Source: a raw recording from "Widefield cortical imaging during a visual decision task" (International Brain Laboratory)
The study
A head-fixed mouse turns a wheel to report the side of a visual grating while calcium signals are imaged live across the dorsal cortex. Grating contrast varies, including 0% (no visible grating).

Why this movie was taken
It is one recording of many, from several mice and days, made to follow cortical activity during the task; nobody chose it for what it shows, and it may be uneventful. Left panel: fluorescence under 470 nm light. Right panel: change from the excerpt's mean (mid-grey none, white +6%, black -6%), not corrected for blood flow, so brightness changes may mix calcium and blood signals. One contrast is used for the whole movie. It has 417 frames from 0 to 40.0 s, about 0.1 s apart. Grating onset, side, contrast (reward): 1.2 s right 0% (1.4); 7.9 right 25% (8.2); 11.2 left 6.25% (11.5); 14.2 left 0% (14.5); 18.0 left 12.5% (18.5); 22.2 left 12.5% (22.5); 25.7 left 100% (25.9); 29.6 left 100% (30.0); 33.4 left 0% (33.7); 36.4 left 100% (36.7); 39.2 left 12.5% (39.5). Scale, orientation and mouse line are not recorded.

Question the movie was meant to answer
Does the signal across the dorsal cortex change during the excerpt, where, and is any change related in time to gratings or rewards?

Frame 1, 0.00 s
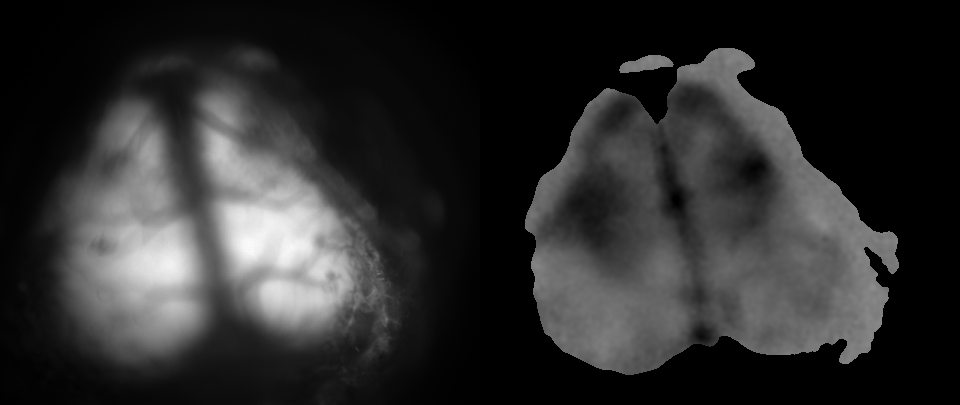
The dorsal cortex of this head-fixed mouse is a sheet of visual, somatosensory, motor and association areas in two hemispheres, linked through the callosum and thalamus. Spiking and synaptic input let calcium into neurons, and a calcium indicator, probably GCaMP although the line is not recorded, brightens under 470 nm light. Each point therefore pools many cells and their processes. Active tissue also draws in blood about a second later, and haemoglobin absorbs this light, so a dark patch can mean less calcium or more blood. The task asks how the cortex turns a grating into a wheel turn and then registers reward, with 0% trials giving the animal no grating to see.

The hemispheres taper toward what is probably the front and flank the dark sagittal sinus, with surface veins branching across them. Now, 1.2 s before the first listed trial, the cortex is not at its average level: a broad lateral region in one hemisphere and a smaller, sharper one in the other, probably sensorimotor cortex, sit several percent below the mean, while posterior, probably visual, cortex lies closer to it. The sinus is low too, which suggests that blood contributes. This could be a lull in activity or the vascular aftermath of earlier movement; one frame cannot separate them.

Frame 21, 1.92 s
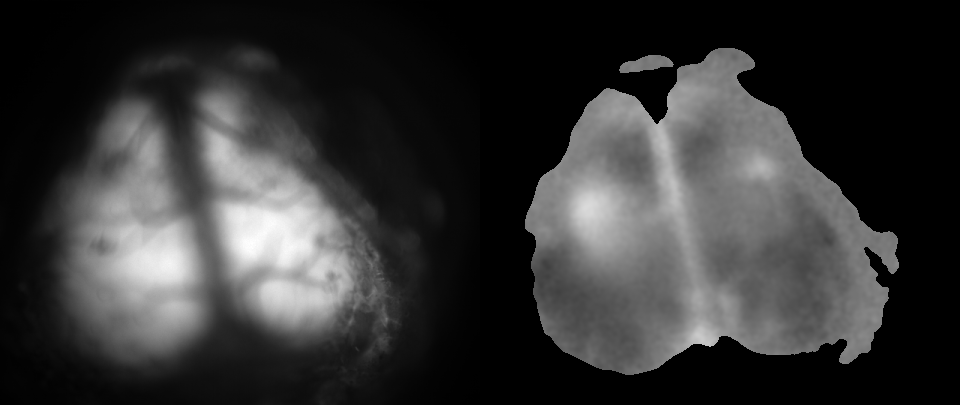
Lateral, probably sensorimotor, cortex becomes active around the first reward, while a larger vascular or mechanical event passes over the surface. From about 0.5 s the sagittal sinus and its tributary veins darken, before the trial starts at 1.2 s. Then, between 1.25 and 1.44 s, as the reward arrives, the sinus swings from about -11% to +17%; it stays bright to 1.83 s and drops close to its mean by 1.92 s. A signal that follows vessels and reverses within 0.2 s is unlikely to be neuronal calcium or ordinary blood-flow coupling. Venous blood probably filled and then emptied, or the brain moved in depth as the mouse strained or turned the wheel.

Two patches that were low at the start now outlast that flash: a broad one in one hemisphere and a smaller, fainter one in the other. They do not follow vessels, so calcium entry into neurons driven by turning the wheel or licking is a plausible cause. Posterior, probably visual, cortex lies slightly below its mean, as might be expected at 0% contrast. With reward at 1.4 s, movement and reward cannot be separated here.

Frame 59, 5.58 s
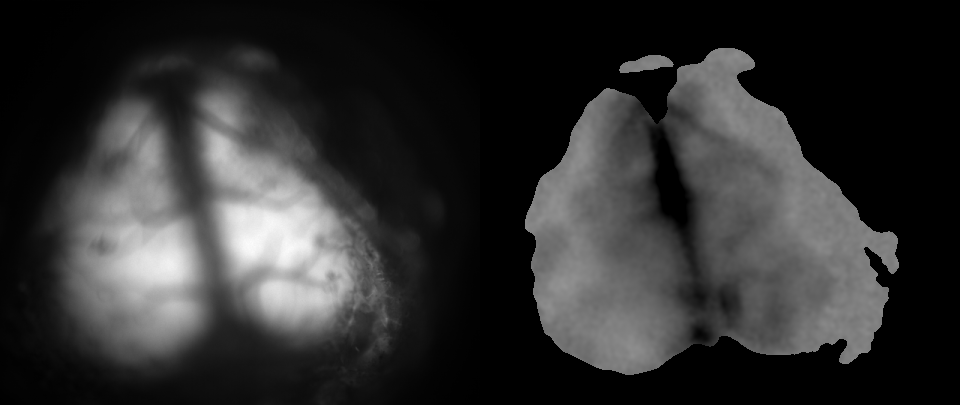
After the reward, sensorimotor activity spreads and ends, and the same territory then probably fills with blood. By 2.50 s the lateral patches have broadened toward the midline and become more alike in the two hemispheres, as callosal coupling or a bilateral movement such as licking could produce. By 3.17 s they are gone, leaving one small focus further lateral, perhaps face or whisker cortex.

From about 3.1 s anterior and lateral cortex darkens on both sides. The early foci reach about -5% by 3.46 s, about two seconds after reward, as the sinus and its tributaries darken too, and one side stays deep through 4.33-5.00 s with medial cortex. Dilated arterioles and venous filling would explain this, though neuronal quieting could add to it.

Posterior, probably visual, cortex in one hemisphere instead brightens from 3.75 s, peaks near +4% at 4.13 s and fades by 5.00 s. No listed grating is near, so spontaneous activity or self-generated movement is more likely than a grating response. By 5.58 s most cortex is returning toward its mean, while the sinus remains dark.

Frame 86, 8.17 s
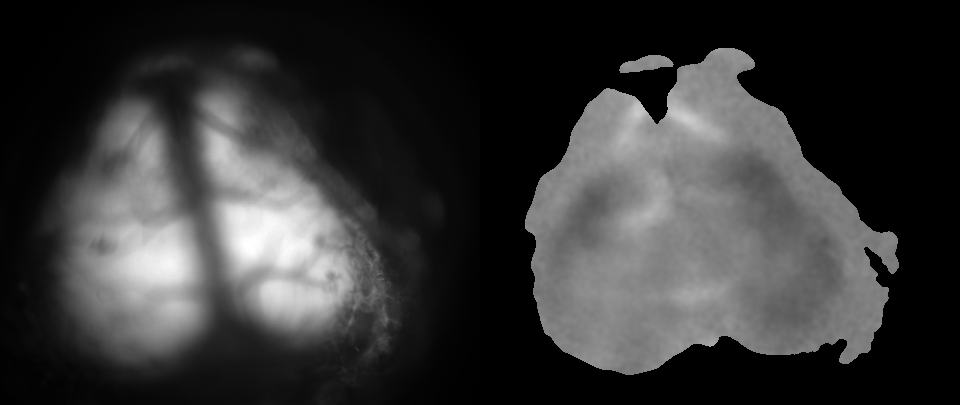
Outside any trial, the venous event and a burst of sensorimotor activity occur together about two seconds before the 25% grating, so neither grating nor reward triggered them. Between 5.58 and 5.77 s the sinus swings from about -9% to +13% with its tributaries, much as around the first reward. As this fades, both hemispheres brighten in anterior and lateral territory, and by 6.15 s paired, nearly mirror-image foci near +6% stand out with no vessel beneath them. They remain at 6.44 s, when the sinus is dark again, as synchronised calcium entry during a bilateral movement such as licking or grooming could produce. Much the same territory falls below its mean by 7.31 s, a delay that fits dilating arterioles bringing in light-absorbing blood, perhaps with neuronal quieting.

The sinus can therefore flip without a trial, which favours movement, through venous pressure or brain displacement.

At 8.17 s, 0.3 s after grating onset and just before the listed reward, the sinus has risen in one frame from about -7% to just above its mean, so the next flip is already under way. Posterior, probably visual, cortex shows no clear one-sided brightening. Narrow bright bands near the midline partly follow veins, so they are weak evidence for a grating response.

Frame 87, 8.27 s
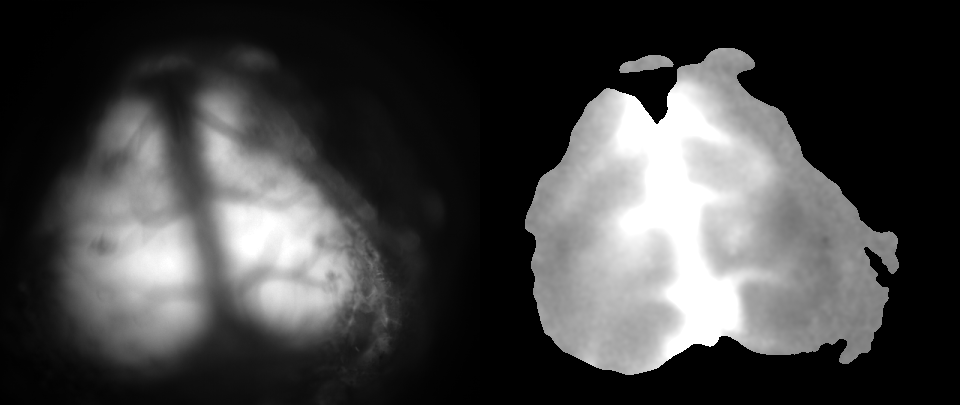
The sagittal sinus and the veins draining into it probably lose light-absorbing blood abruptly, or the brain moves in depth, just as reward arrives (8.2 s). The rise that began by 8.17 s, before the listed reward, now carries the sinus from about +1% to +17% in 0.1 s along its whole length, with blunt extensions along its tributaries. That is too fast and too vessel-shaped for neuronal calcium or ordinary blood-flow coupling. Both sides of the sinus brighten, which argues against a simple sideways shift, and the dim lateral margin rises by less than about 1%, which argues against stray light. In other head-fixed mice, the large veins draining to the sagittal sinus lose haemoglobin rapidly when locomotion starts (PMC11931294); a wheel turn or lick could do this here, although the change is steeper than vessel constriction alone would lead one to expect.

The faint midline bands at 8.17 s lie where these extensions appear, so they were probably its beginning. Medial cortex also rises on both sides, perhaps partly from calcium entry, while lateral cortex changes less. Posterior cortex shows no separable grating response, and the flash resembles the one at 1.44 s, also at a reward.

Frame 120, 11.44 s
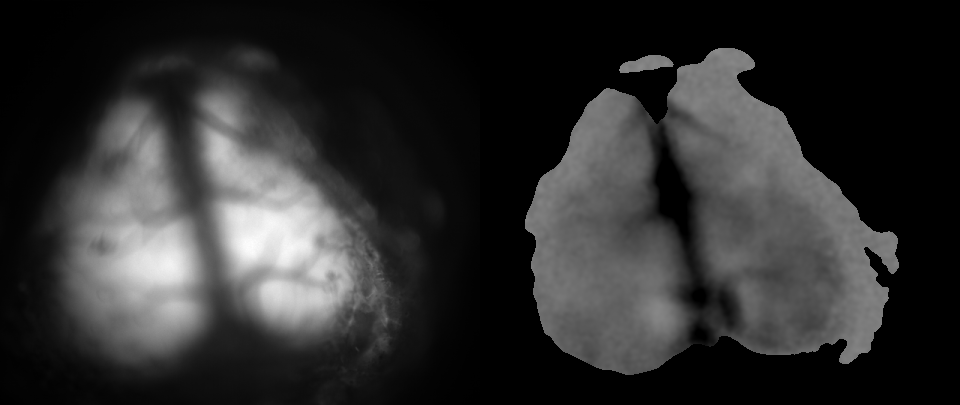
After the 8.2 s reward, cortical activity probably shifts from sensorimotor toward posterior association and visual areas, before blood dims the sensorimotor part. By 8.46-8.56 s, about 0.3 s after reward, a compact lateral focus near +6% lights up in one hemisphere and a matching anterolateral one in the other, as calcium entry during licking could produce. The brain also jerks slightly sideways at 8.46 s, while the sinus is dimming, so sideways motion does not make the flash. By 9.33 s the second hemisphere also has a chain of patches bordering its posterior cortex, and by 9.81 s these extend posterolaterally, while the opposite posterior cortex brightens more diffusely. This comes over a second after grating onset, so movement, arousal or post-reward processing fits better than an onset response.

By 10.29 s paired dark patches cover much of the earlier sensorimotor territory, about two seconds after the foci, a delay that fits inflowing blood. The sinus, dark since about 9.4 s, touches its mean for one frame at 10.38 s and is strongly dark again by 10.77 s.

At 11.44 s, 0.2 s after the 6.25% grating, a faint posteromedial patch in one hemisphere stands out beside the sinus, but it began to rise by 11.0 s, before the grating, so the grating did not cause it.

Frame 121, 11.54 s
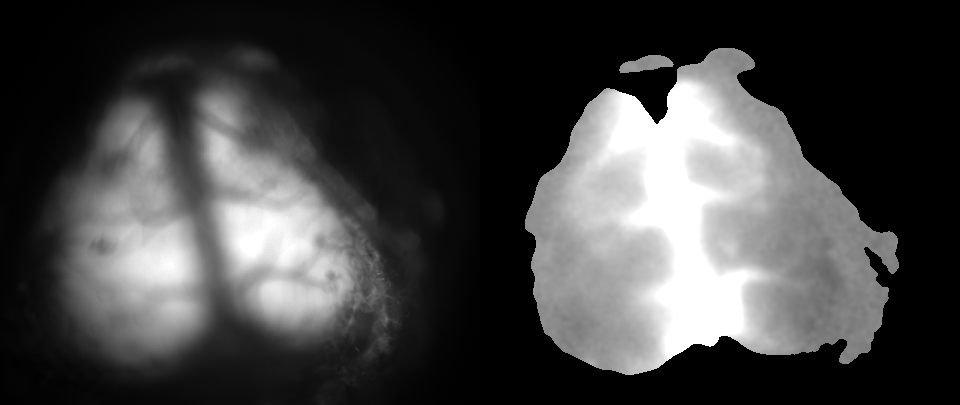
The sagittal sinus and its tributaries probably lose light-absorbing blood abruptly again, or the brain moves in depth, within 0.1 s of the 11.5 s reward. The sinus swings from about -9% to +16% between two frames, with paired branches along the transverse veins. That is again too fast and too vessel-shaped for calcium or ordinary blood-flow coupling.

The flash again follows a dark sinus, as around the first two rewards, so filling before the event may set up the size of the swing. Three rewards have now come with this event, which points to something the mouse does around them, such as bracing, finishing the wheel turn or licking. The same swing at 5.67 s, far from any reward, suggests that movement matters more than reward itself.

Anterior and medial cortex also rises on both sides, perhaps partly through calcium entry, while lateral cortex changes less. The flash covers part of the faint posteromedial patch, which was already rising before the 6.25% grating, so no visual response to that grating is shown.

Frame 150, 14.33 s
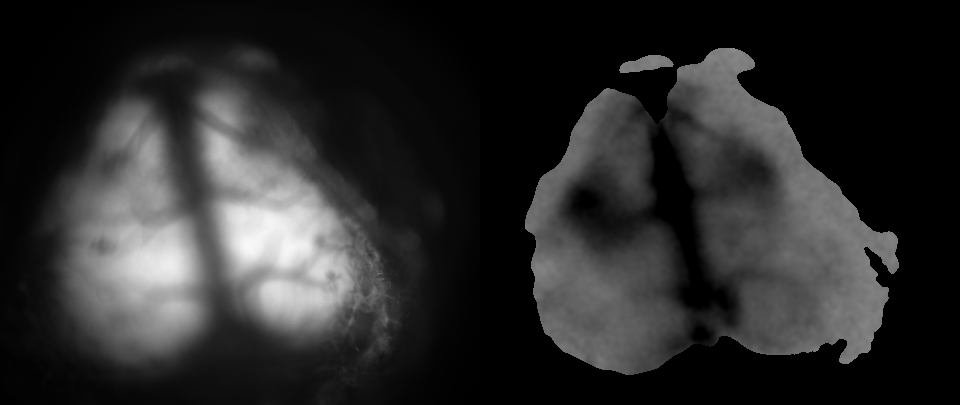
Sensorimotor cortex fires its strongest paired burst so far, over a second after the 11.5 s reward and before the next trial, so probably during a body or limb movement. A lateral focus is already near +6% in one hemisphere by 11.73 s, with a faint anterolateral partner opposite, and it persists as the tributary flash fades by 12.02 s. By 12.88 s two large patches exceed +6%, one in each hemisphere, the second well posteromedial to its faint precursor. By 13.37 s the first has weakened and its centre lies more medially. This round, vessel-independent shape fits calcium entry as activity passes from perhaps face or forelimb cortex to trunk or hindlimb cortex.

Both patches collapse by 13.85 s. Darkness at 14.33 s is deepest over the early foci, two to three seconds after they appeared, which fits inflowing blood, perhaps with quieting. The sinus stays bright through 12.50 s, flares again at 12.98 s and then becomes strongly dark, so its excursions are not always brief flashes. At 0.1 s into the 0% trial, posterior cortex shows no distinct response.

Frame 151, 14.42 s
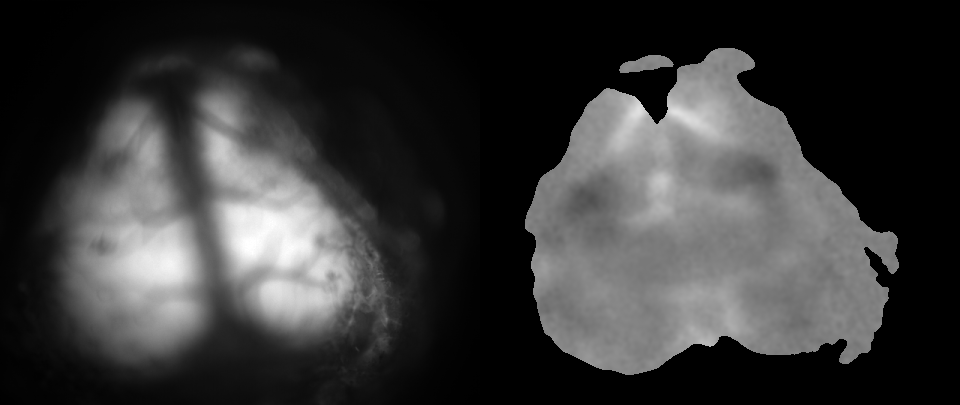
The sagittal sinus probably loses light-absorbing blood abruptly once more, or the brain moves in depth, within a single 0.1 s frame. The sinus climbs from about -10% to slightly above its mean, and paired anterior tributaries brighten on both sides. Because this begins just before the listed 14.5 s reward, reward delivery is unlikely to start it. With no grating to see, a wheel turn or bracing as the mouse commits to a choice is a better candidate, although no movement record is shown.

Nearly all the cortex also rises, by a few percent near the midline and by less than about 1.5% at the lateral margin, much as in the flip at 8.27 s, so a brain-wide fall in blood volume or diffuse arousal-related calcium may add to it. Tissue outside the window does not brighten, which argues against a lighting change. The paired sensorimotor patches still lie below their mean, though less deeply, so their local blood excess or quieting outlasts the widespread event. Posterior cortex shows no separate visual response.

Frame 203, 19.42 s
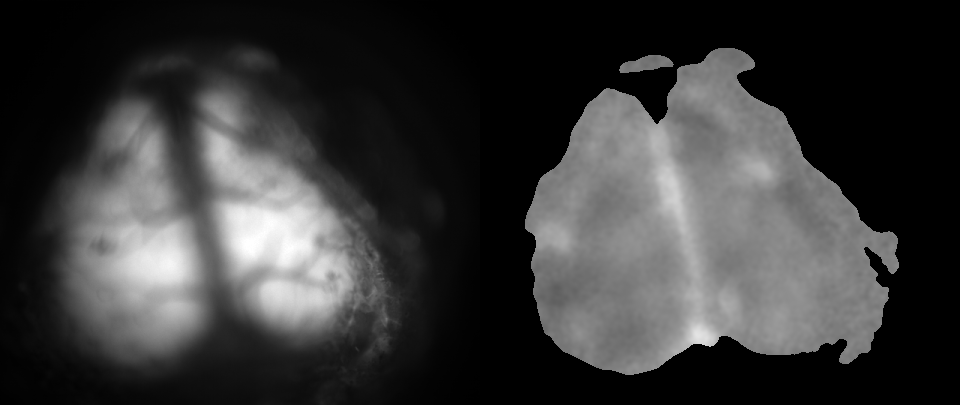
Anterior and lateral cortex in both hemispheres becomes active twice, once without a trial and once around the 12.5% trial. After the foci that follow the 14.5 s reward, paired lateral spots dim by 16.44-16.73 s. The sinus then flashes briefly to about +8% at 16.83 s, and by 17.12 s a broad anterolateral arc brightens on both sides, about 0.9 s before the grating. A spontaneous movement could drive both the venous event and this calcium rise.

The sinus is dark again from 17.5 s. It starts up at 18.27 s, 0.3 s after the grating and 0.2 s before the 18.5 s reward, and passes +6% by 18.37 s, so reward cannot start this flip; a wheel turn or bracing fits better. At 18.56 s paired arcs brighten over probable motor and sensorimotor cortex, barely after reward, so calcium entry during choice or wheel turning is more likely than a reward response. Posterior, probably visual, cortex shows no clear one-sided response.

By 19.42 s the arcs have shrunk to a lateral focus in one hemisphere and an anterolateral one in the other. An anterolateral focus stood out at 15.29 s too, also about 0.8 s after a reward, which suggests a repeated post-reward action such as licking.

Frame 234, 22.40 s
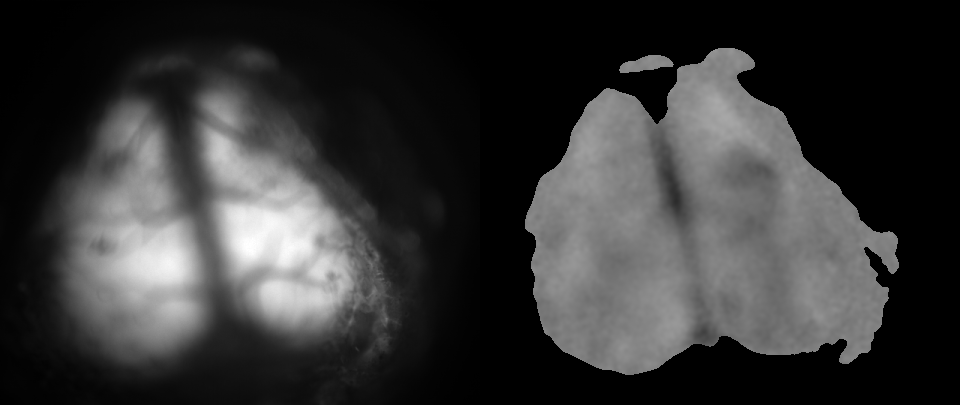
After the 18.5 s reward, the cortex probably goes through a broad active phase and then a blood-dominated one, all between trials. At 19.90 s nearly the whole cortex brightens, with the anterolateral focus and a few posterior patches in that hemisphere standing out, as arousal- or movement-related calcium entry could produce. By 20.38 s this has largely gone and paired dark areas form over sensorimotor cortex, about two to three seconds after the arcs at 18.56 s. At 20.77 s the sinus flashes to about +11% for one frame with no trial near it, perhaps a small movement, while the dark areas stay. It then darkens steadily, passing -6% by 21.44 s. Inflowing blood and venous filling would explain this, though quieting could add to it. In one hemisphere the lateral dark area lifts by 21.92 s while more medial cortex stays dark, so the areas do not change together.

A posterior patch brightens by 21.92 s, before the 22.2 s grating, so the grating did not cause it. By 22.40 s, 0.2 s after grating onset and before reward, most cortex and much of the sinus have risen toward their mean, again without needing reward. Posterior cortex shows no distinct response.

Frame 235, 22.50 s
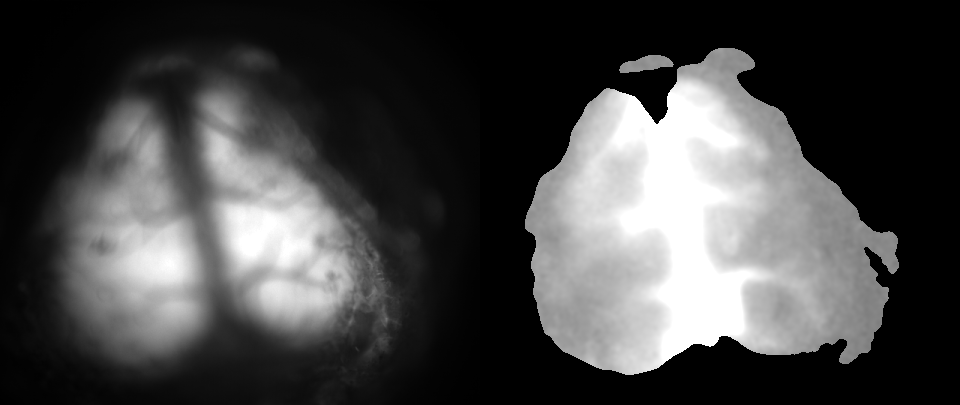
The sagittal sinus and its draining veins probably lose light-absorbing blood abruptly again, or the brain shifts, within the 0.1 s that ends at the 22.5 s reward. The sinus goes from partly dark to beyond +6% along its full length, with blunt arms following the transverse tributaries on both sides, too fast and vessel-shaped for calcium alone. Because the sinus had already been climbing from below -6% by 22.40 s, the recovery began before reward. Finishing the wheel turn or bracing is therefore a better candidate than reward itself, though no movement record is shown.

Medial and anterior cortex between the veins also rises by a few percent in both hemispheres, perhaps partly from movement-related calcium entry, while far lateral cortex barely changes. The dark anterolateral patch in one hemisphere lifts too, so whatever held it down is now outweighed. Posterior cortex shows no separable one-sided response 0.3 s after the 12.5% grating, although the flash could hide a weak one near the midline.

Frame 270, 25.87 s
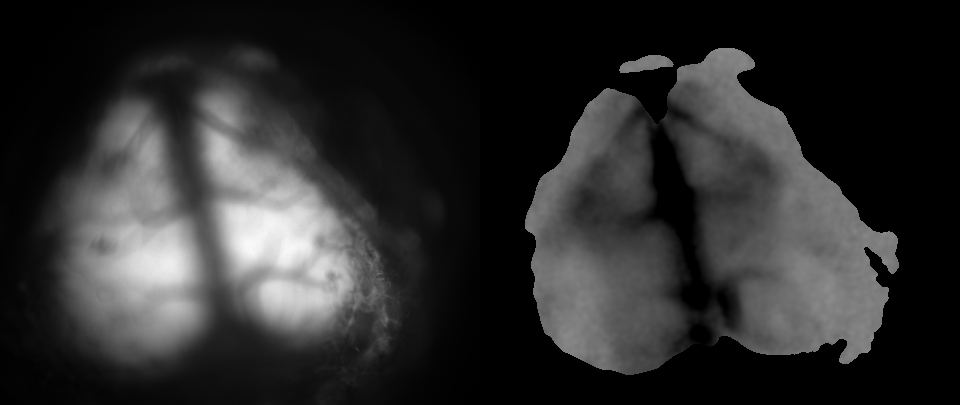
Sensorimotor cortex answers the 22.5 s trial with a paired burst, dims, and then activates again on one side before the next trial. By 22.79 s, 0.3 s after reward, anterolateral foci near +6% stand out on both sides while the sinus is also bright. By 23.65 s the sinus has fallen below its mean but the patches persist, a compact focus above +6% in one hemisphere and a broader, weaker one opposite. Their independence from the vessels supports calcium entry, probably during licking or another post-reward movement.

Both patches are gone by 24.23 s and lateral cortex falls to about -4% by 24.42 s, roughly 1.6 s after the foci, which fits inflowing blood. The sinus flashes for one frame at 24.52 s, without a trial, and an anterolateral focus then brightens to about +4% in one hemisphere at 25.0 s, so a spontaneous, perhaps one-sided movement is likely. Paired darkness and a very dark sinus return by 25.77 s.

At 25.87 s, about 0.2 s into the 100% grating and before the sinus flips, a small lateral part of posterior, probably visual, cortex rises by about 0.9% in one hemisphere only. This could be an early visual response, though one trial cannot show it.

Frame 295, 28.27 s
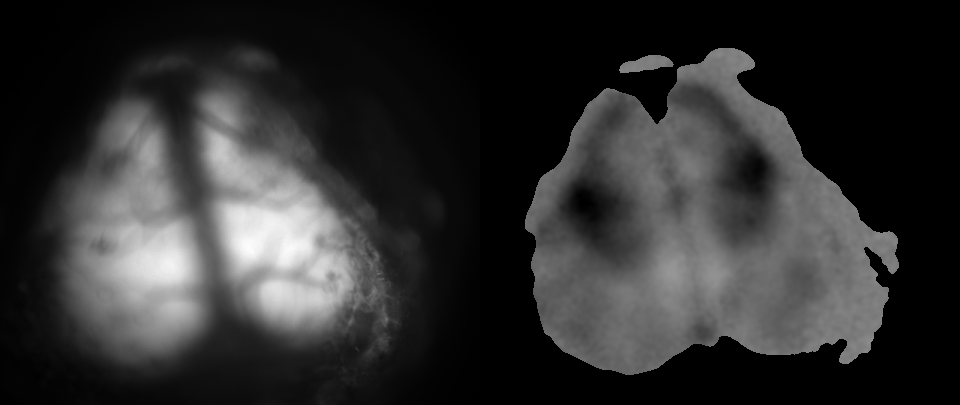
Sensorimotor cortex activates on both sides after the 100% trial, and much the same territory then probably fills with blood. At 25.96 s, as the reward arrives, the sinus flips from about -10% to +7% in one frame and reaches about +20% in the next. By 26.25 s, about 0.35 s after reward, anterolateral patches away from it brighten in both hemispheres, as calcium entry during wheel turning or licking could produce. One compact focus persists to 27.12 s, when activity also appears in central cortex on both sides and, by 27.40 s, in posterolateral patches, probably movement or arousal related.

Paired dark spots form by 27.88 s and reach about -6% by 28.1 s, centred near the early foci a little under two seconds after they lit up. The sinus is then only a few percent below its mean, so general venous filling explains them poorly; local arteriolar inflow fits better, perhaps with quieting.

The lateral posterior patch that stood out in one hemisphere at 25.87 s stays brighter than its opposite partner through 26.25 s, but it now lies beside a swinging vein and after reward, so it adds little to the case for a visual response.

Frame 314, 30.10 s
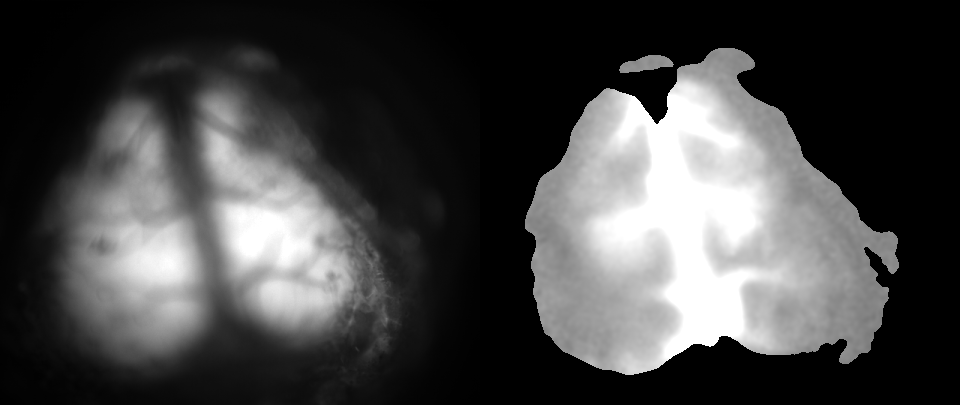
Sensorimotor cortex becomes active just before the sagittal sinus flips, at the end of a long dark plateau before the choice. After a one-frame flash at 28.37 s, without a trial, the sinus passes -6% by about 28.7 s and stays there, tributaries dark too, through 29.81 s, 0.2 s after the 100% grating. In this task the mouse must hold the wheel still for 0.4-0.7 s before a grating appears (PMC8137147), so the plateau may mark stillness and the flip the movement that ends it; no wheel trace is shown to test this.

The paired sensorimotor dark spots become shallower with the flash, one side more than the other, and persist through the plateau, which fits lingering blood or quieting.

At 29.90 s, with the sinus still about -7% and the listed reward 0.1 s away, rounded mid-hemisphere patches rise on both sides, reaching about +4% by 30.00 s while the sinus is only at its mean. Their shape and lead over the vessels fit calcium entry, perhaps limb or trunk cortex during the wheel turn. The sinus then exceeds +6% along its length at 30.10 s. A small lateral posterior area in one hemisphere rises by about 0.6% from grating onset to 29.81 s while its opposite partner does not, a possible weak visual response.

